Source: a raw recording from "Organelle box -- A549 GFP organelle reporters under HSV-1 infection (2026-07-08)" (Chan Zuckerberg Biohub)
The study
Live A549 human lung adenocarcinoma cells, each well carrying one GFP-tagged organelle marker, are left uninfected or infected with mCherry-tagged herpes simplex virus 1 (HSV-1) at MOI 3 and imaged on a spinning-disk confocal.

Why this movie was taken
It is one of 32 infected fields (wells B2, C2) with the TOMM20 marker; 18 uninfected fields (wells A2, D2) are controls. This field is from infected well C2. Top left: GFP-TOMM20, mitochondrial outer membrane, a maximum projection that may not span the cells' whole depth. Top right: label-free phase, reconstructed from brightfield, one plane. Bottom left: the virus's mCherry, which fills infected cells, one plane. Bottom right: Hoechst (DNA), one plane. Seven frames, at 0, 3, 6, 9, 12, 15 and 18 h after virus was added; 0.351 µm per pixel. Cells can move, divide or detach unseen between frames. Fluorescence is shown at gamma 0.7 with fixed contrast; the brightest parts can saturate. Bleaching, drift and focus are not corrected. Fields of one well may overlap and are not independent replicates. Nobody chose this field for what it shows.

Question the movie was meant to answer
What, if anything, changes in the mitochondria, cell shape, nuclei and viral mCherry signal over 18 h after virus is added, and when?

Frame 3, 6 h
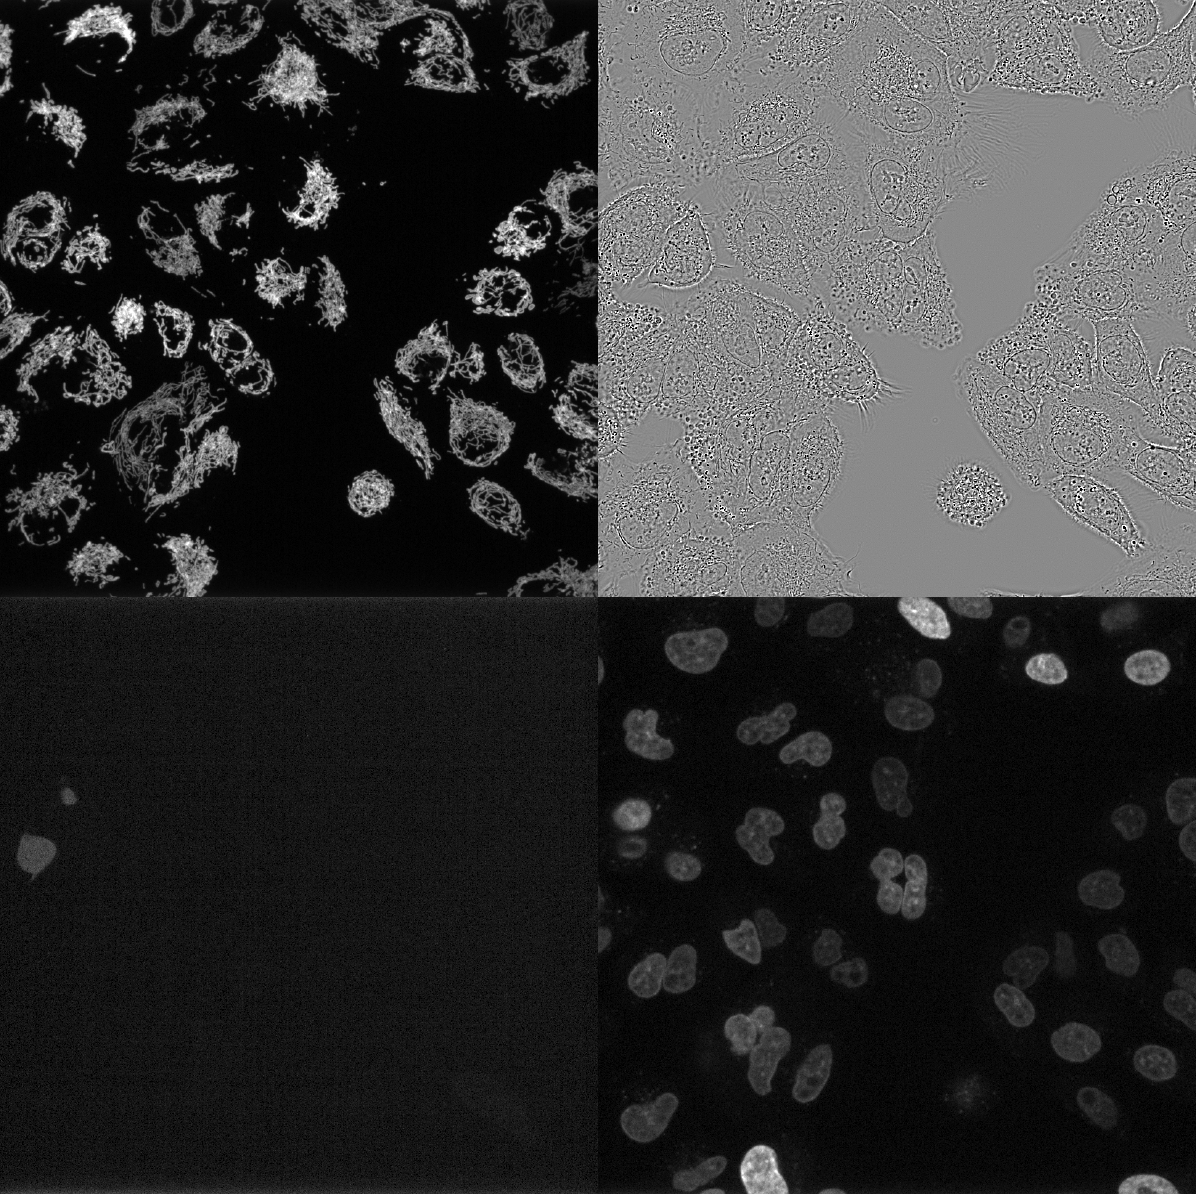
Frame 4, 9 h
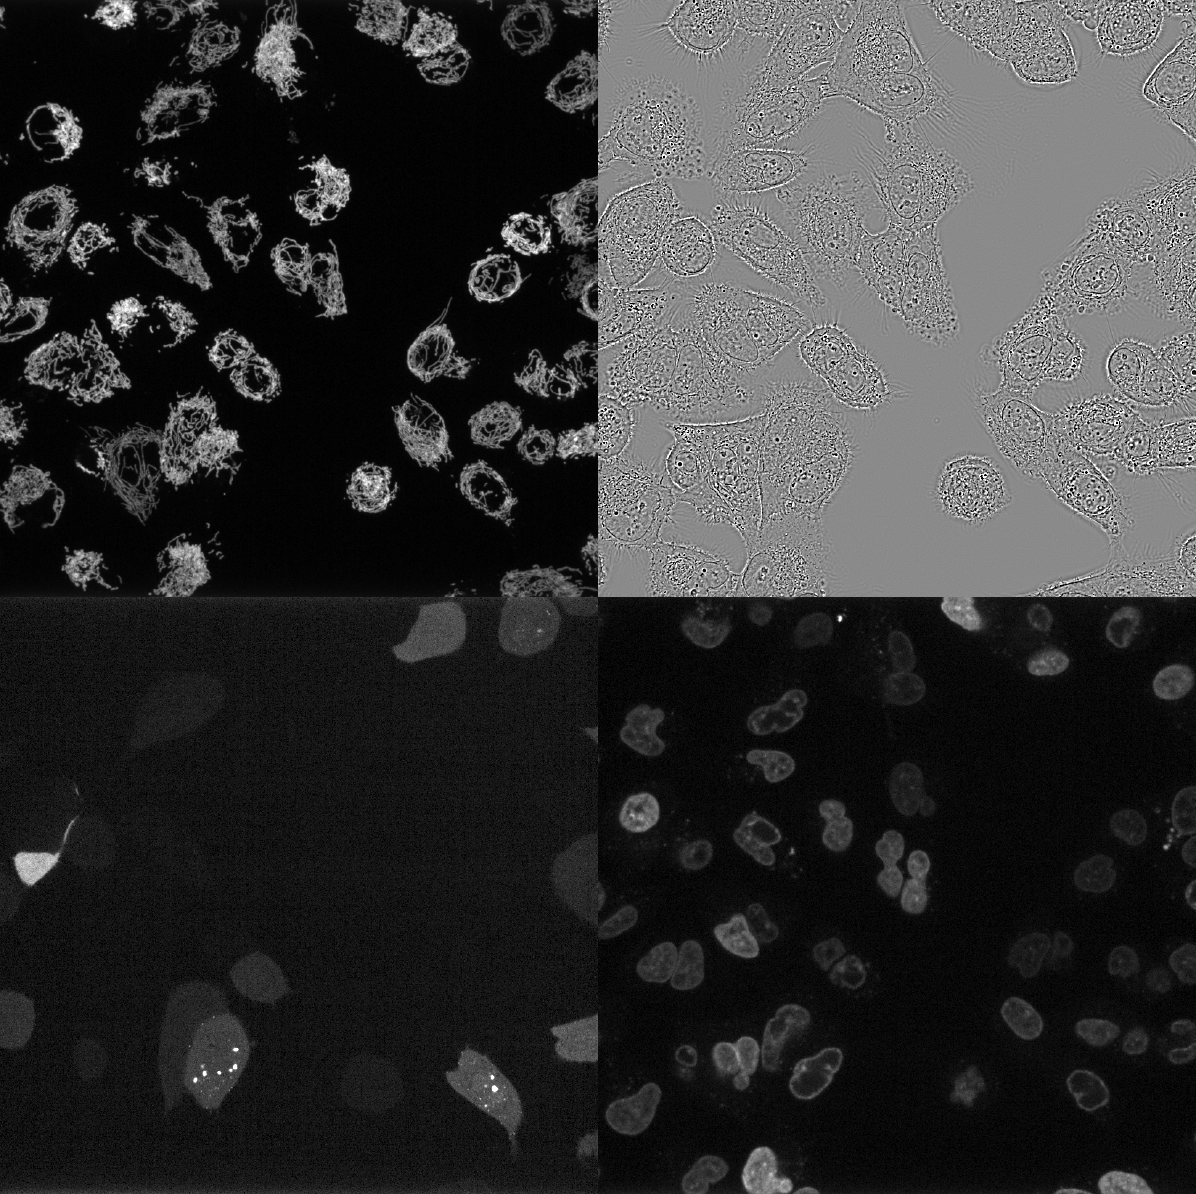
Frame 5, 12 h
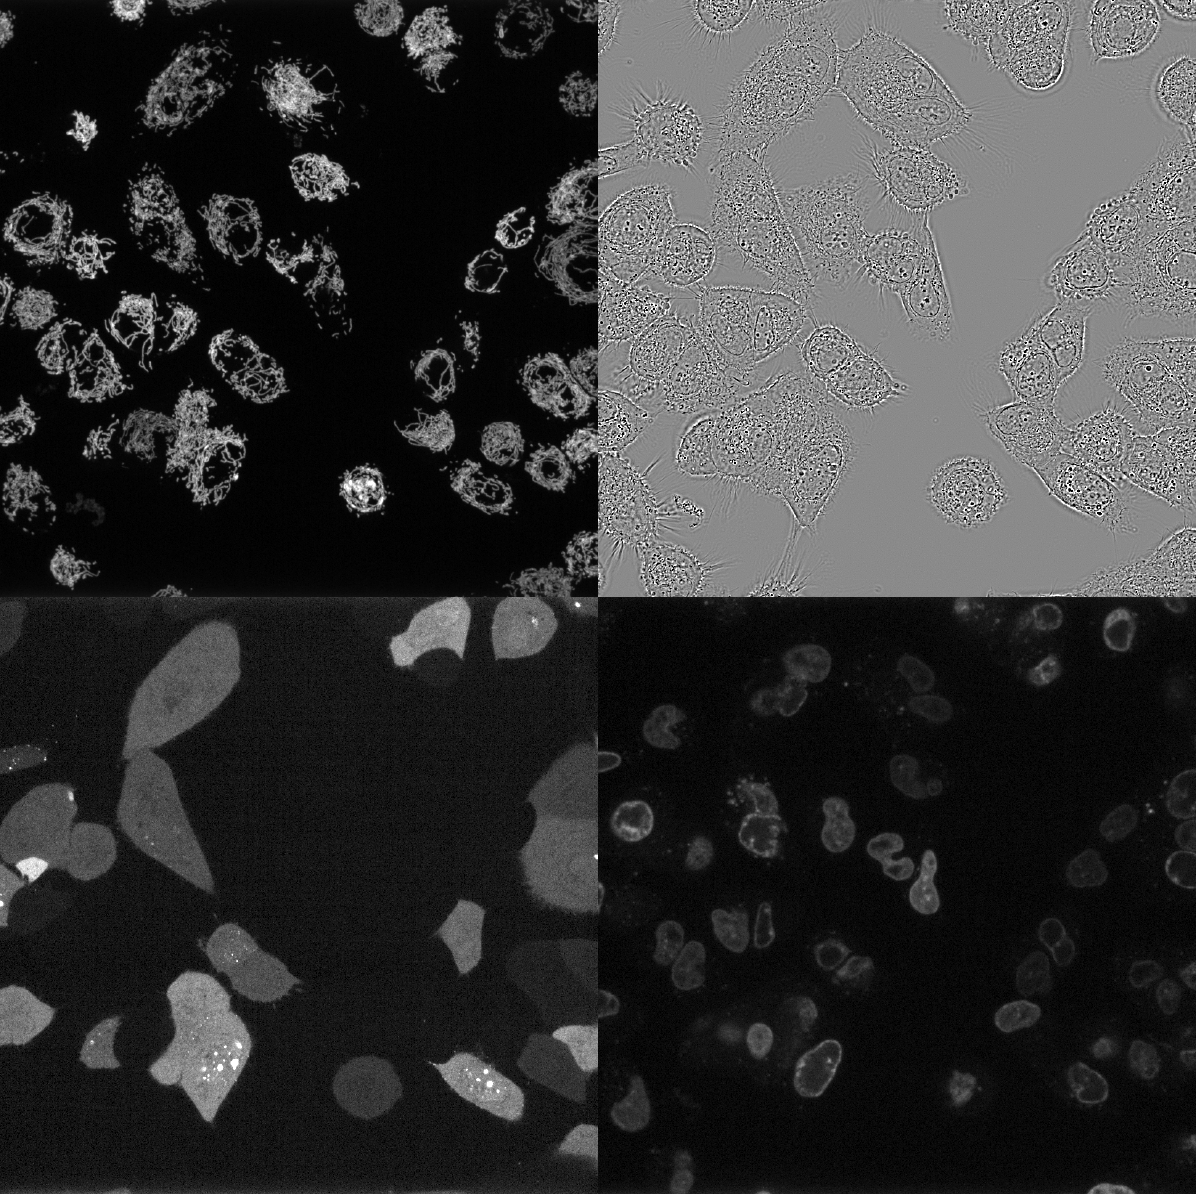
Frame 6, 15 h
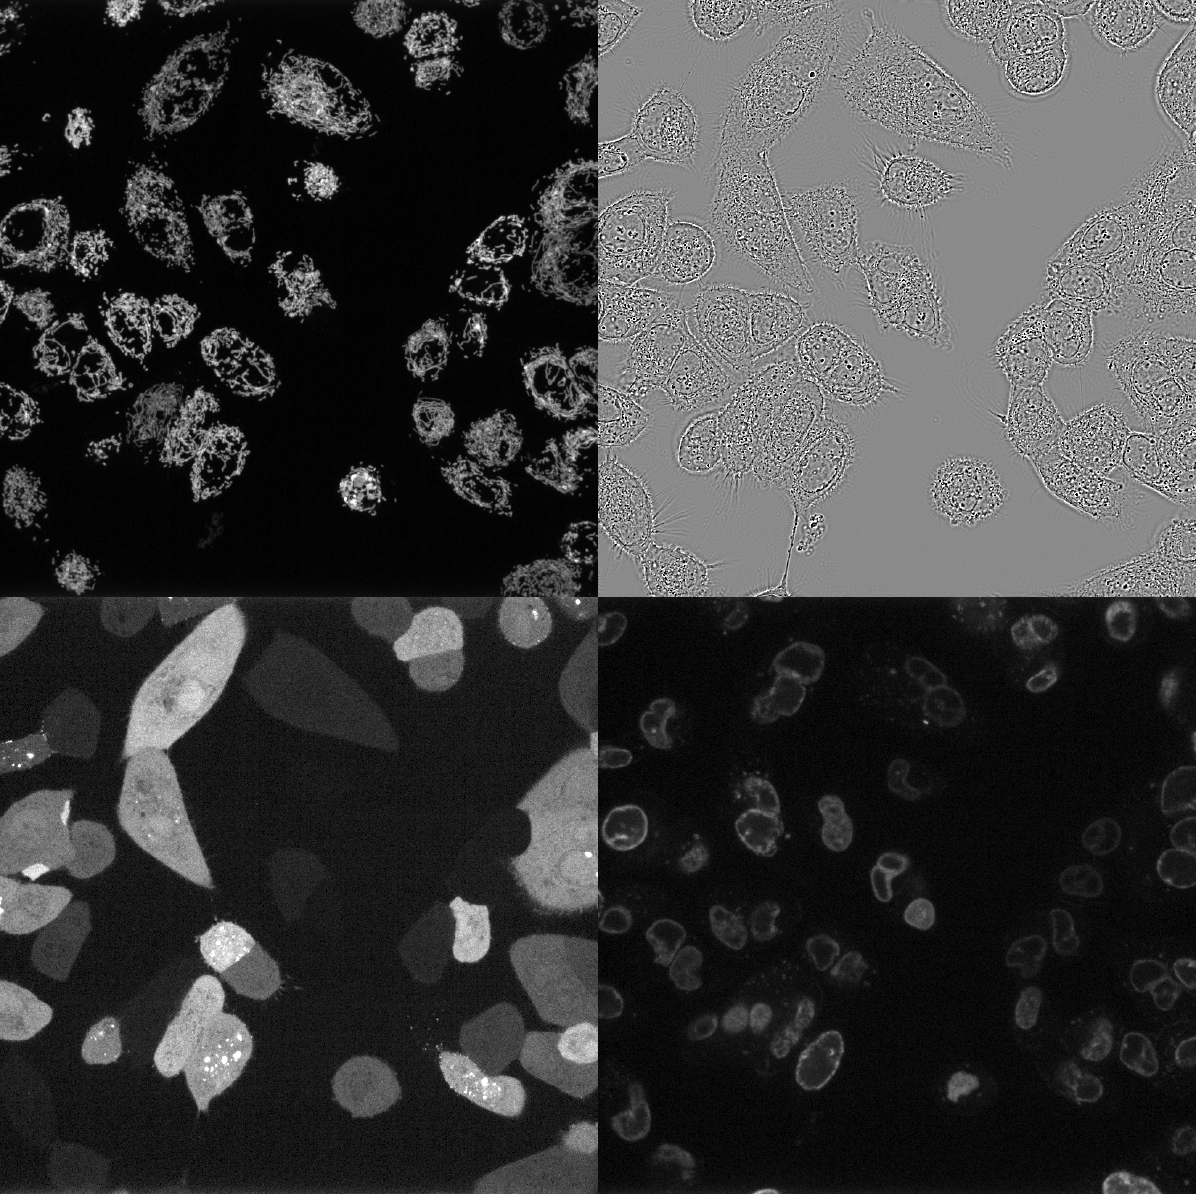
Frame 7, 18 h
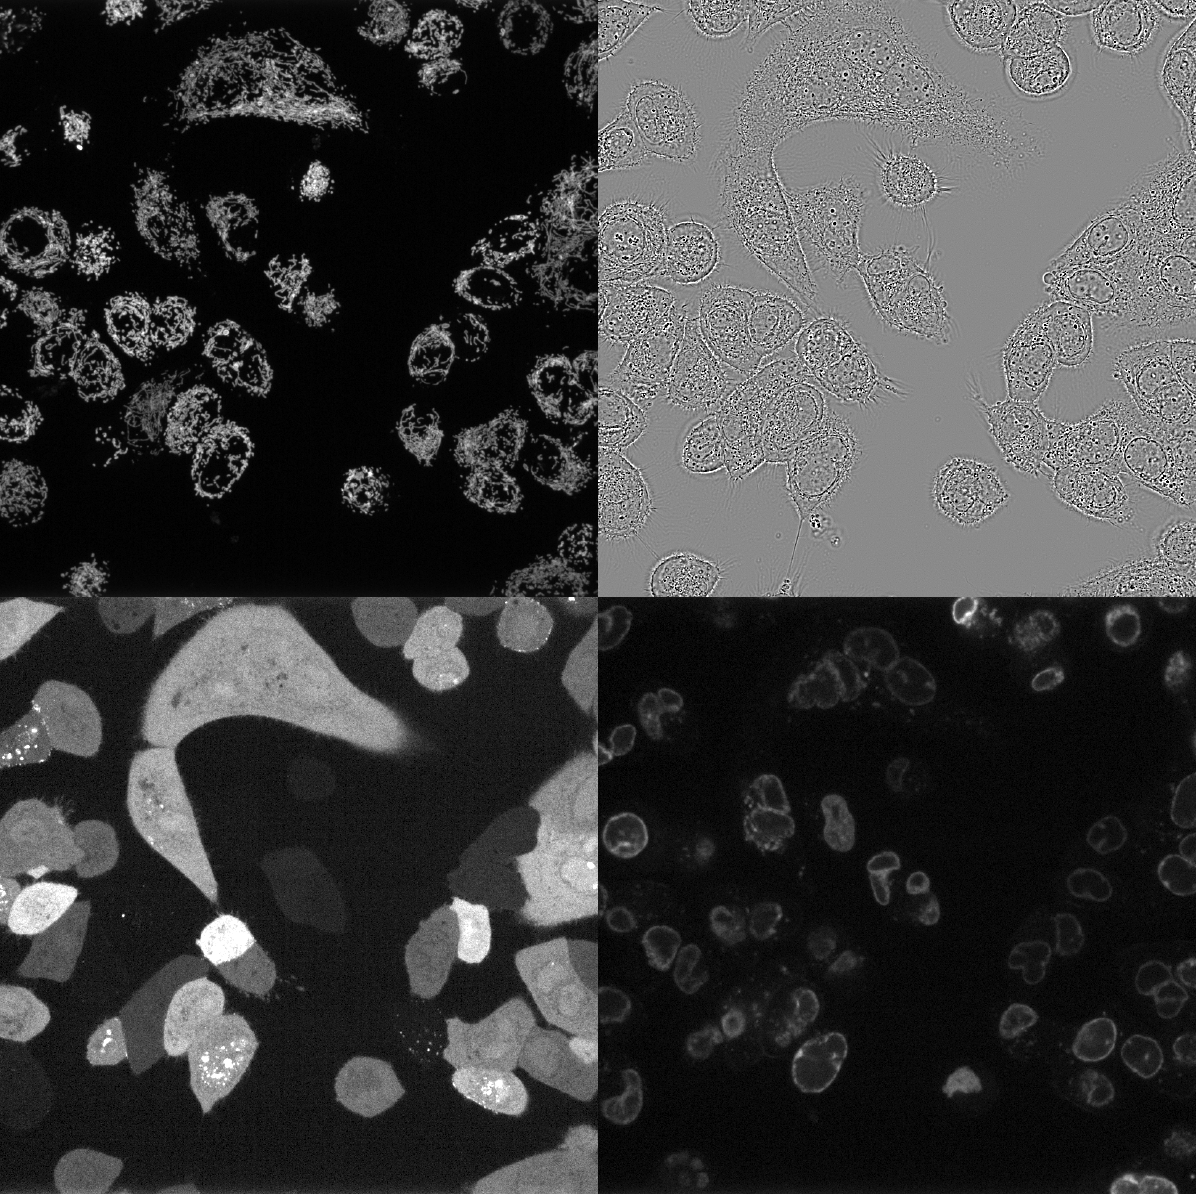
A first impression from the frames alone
Fusion may be selective: advanced infected cells join less advanced neighbours but not each other. Seen: two strongly positive binucleate bodies touch tip to tip at 12, 15 and 18 h and keep separate outlines. Between 15 and 18 h the upper one is replaced by a larger four-nucleus body that occupies the place of its much dimmer neighbour. The two apparent fusions at 12 h were also unequal, each pairing a faintly positive cell with one lacking detectable mCherry. Established: HSV-1 gD made in infected cells can bind or remove entry receptors such as nectin-1, which limits superinfection. Inference: cells late in expression may be poor fusion targets, while early or uninfected neighbours still display receptor. Counting against it, the events are very few, the tip contact is small, fusion of equally bright cells would be hard to recognise, and several bright-dim contacts elsewhere did not fuse.

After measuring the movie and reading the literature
Unequal infected cells merged; selectivity is not shown
In a herpes-infected culture a brightly infected cell merged with a much dimmer neighbour while staying separate from an equally bright one, but most unequal neighbours we scored (21 of 27 contact intervals) did not merge either, so these films do not show that infected cells choose less infected partners.

The decisive test, fusion chance against brightness ratio with contact length controlled and receptor stained, could not be run. What follows is hand-scored, unblinded evidence from 4 of 32 infected fields, with repeated pairs.

The reported event is real. At 15 h mCherry falls from about 0.5 in the upper body through a gap to 0.05 in its neighbour; at 18 h the line is flat at 0.41-0.53. Areas add up approximately (10,836 + 10,004 to 23,377 px), about four nuclei lie together, and two mitochondrial populations share an outline. Total mCherry rose 1.8-fold, so synthesis accompanied mixing. The equally bright body at the tip kept a dip or step at 12 and 15 h and a distinct outline later, although equal levels at 18 h make that frame less decisive. Of the two 12 h fusions the upper is probable and the lower weak: its cell and the vanished neighbour were near background at 9 h.

Selectivity does not follow. I scored 27 unequal contact intervals (ratio at least 2) with 6 apparent fusions, 3 of them firm, and 19 near-equal intervals with none. Thus 21 of 27 unequal contacts did not fuse. The nominal p of 0.035 becomes 0.24 with firm events only, 0.24 without undetectable partners and 0.07 with a cutoff of 3. Two 12 h ratios in that tally were assumed and proved only roughly measurable. Detection is also biased: fusion is recognised when a brightness step disappears, and equal pairs have no step to lose. Levels can converge without fusion, as in a pair that went from 14-fold to equal with its border intact.

The receptor explanation is untested. In the firm main-field event the dim partner already expressed mCherry and had marginated chromatin. Keratinocytes lose surface nectin-1 by 5-8 h; if A549 behave likewise, which is inference, that partner should also have lost it. A possible fusion of two strongly positive cells in B_2_9 would argue further against the idea, but no GFP mitochondria entered the GFP-poor cell and catch-up is possible, so I count it only as probable.

The maximum projection affects GFP only; the main evidence is single-plane mCherry. Three-hour sampling hides the fusion moment. Controls could not be scored for fusion.

The nearest paper opened, PMC5962101, already reports partner preference: gBsyn viruses favour uninfected neighbours, gKsyn and salubrinal-treated wild type favour infected ones. The record reports no such analysis and no strain. I conclude that sporadic, apparently virus-associated fusion occurs (3 firm events in 2 of 4 infected fields) and that partner choice is unproven.

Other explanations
1. Receptor loss (gD/nectin-1) makes advanced cells poor targets: about 12%. For: all 6 apparent fusions were unequal; gD-dependent nectin-1 loss is published. Against: 21/27 unequal contacts did not fuse; 1 firm partner was already visibly infected. Neither receptor nor gD was imaged, and A549 may differ from the published keratinocytes.
2. Contact geometry: the bright pair meets only at a narrow tip. About 13%. Not testable: contact length was not measured across pairs, and contact of the fusing pair at 15 h is itself unestablished.
3. Dim cells merely catching up, no fusion: rejected for the main 15-18 h event (under 5%), since area, nuclei, mitochondria and flat profile agree. It remains open for B_2_9, where 0.13-0.25 | 0.42 with a sharp step became 0.32-0.6 | 0.34-0.41 without a step, but the GFP-poor cell gained no GFP mitochondria (0.0048 to 0.0041) and the partner had risen from 0.03 to 0.2 in the previous interval. Catch-up also misleads elsewhere: the main top pair went 14.1 -> 1.9 -> 0.9 with outlines distinct, and the lower main pair (3.6 -> 1.0 -> 1.3) was left out as ambiguous.
4. Display, projection or sampling: mCherry and Hoechst are single planes, so overlap out of plane could hide or mimic a border; GFP is a maximum projection, so networks of overlapping cells can appear joined. Neither easily produces the flat single-plane mCherry across the whole main body. Gamma was undone, these bodies are not saturated, and no averaging over time was used. The 3 h gaps hide the fusion itself and any detached cell, which matters most for the 12 h events.

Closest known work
Nearest: PMC5962101 (opened), HSV-1 spread/fusion and PTP1B. Same: partner preference in HSV-1 fusion is discussed (gBsyn mutants prefer uninfected neighbours; gKsyn mutants and salubrinal-treated wild type prefer other infected cells), and nectin-1 loss in infected cells is stated. Differs: population assays with mutants or drug, not live pair-by-pair brightness in untreated A549. Left as new: only the stage-difference idea within infected pairs, which is unproven here.
PMC10950026 (opened): gD necessary and sufficient for nectin-1 loss in keratinocytes, gone by 5-8 h, tracking superinfection exclusion. Same mechanism as proposed; differs in testing virus entry, not cell fusion.
PMC10675736 (opened): strain-dependent syncytia in Vero; no partner choice.
PMC8472851 (opened in passages): review; spread to uninfected cells by virus-induced fusion.
PMC9241892 (abstract only): gD-independent superinfection exclusion.

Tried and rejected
Equal mCherry as proof of fusion: rejected because the top pair converges with outlines intact. B_2_9 as a firm fusion of two advanced cells: downgraded to probable after the GFP test, so I no longer use it as evidence that advanced cells fuse. Automatic thresholds merged touching cells and edge glow, so probes, profiles and cut masks were used. One probe missed its moved cell (main right-big A at 18 h, 0.091); the line profile (0.40/0.60, still stepped) was used, so that pair was scored unfused. The B_2_4 upper/lower pair kept a sharp border. The B_2_4 9 h body already had two nuclei at uniform mCherry: an earlier equal-pair fusion or ordinary binucleation cannot be told apart. Not run: blind scoring, contact-length control, 28 of 32 infected fields. No openly indexed direct test of gD interference with cell fusion was found.

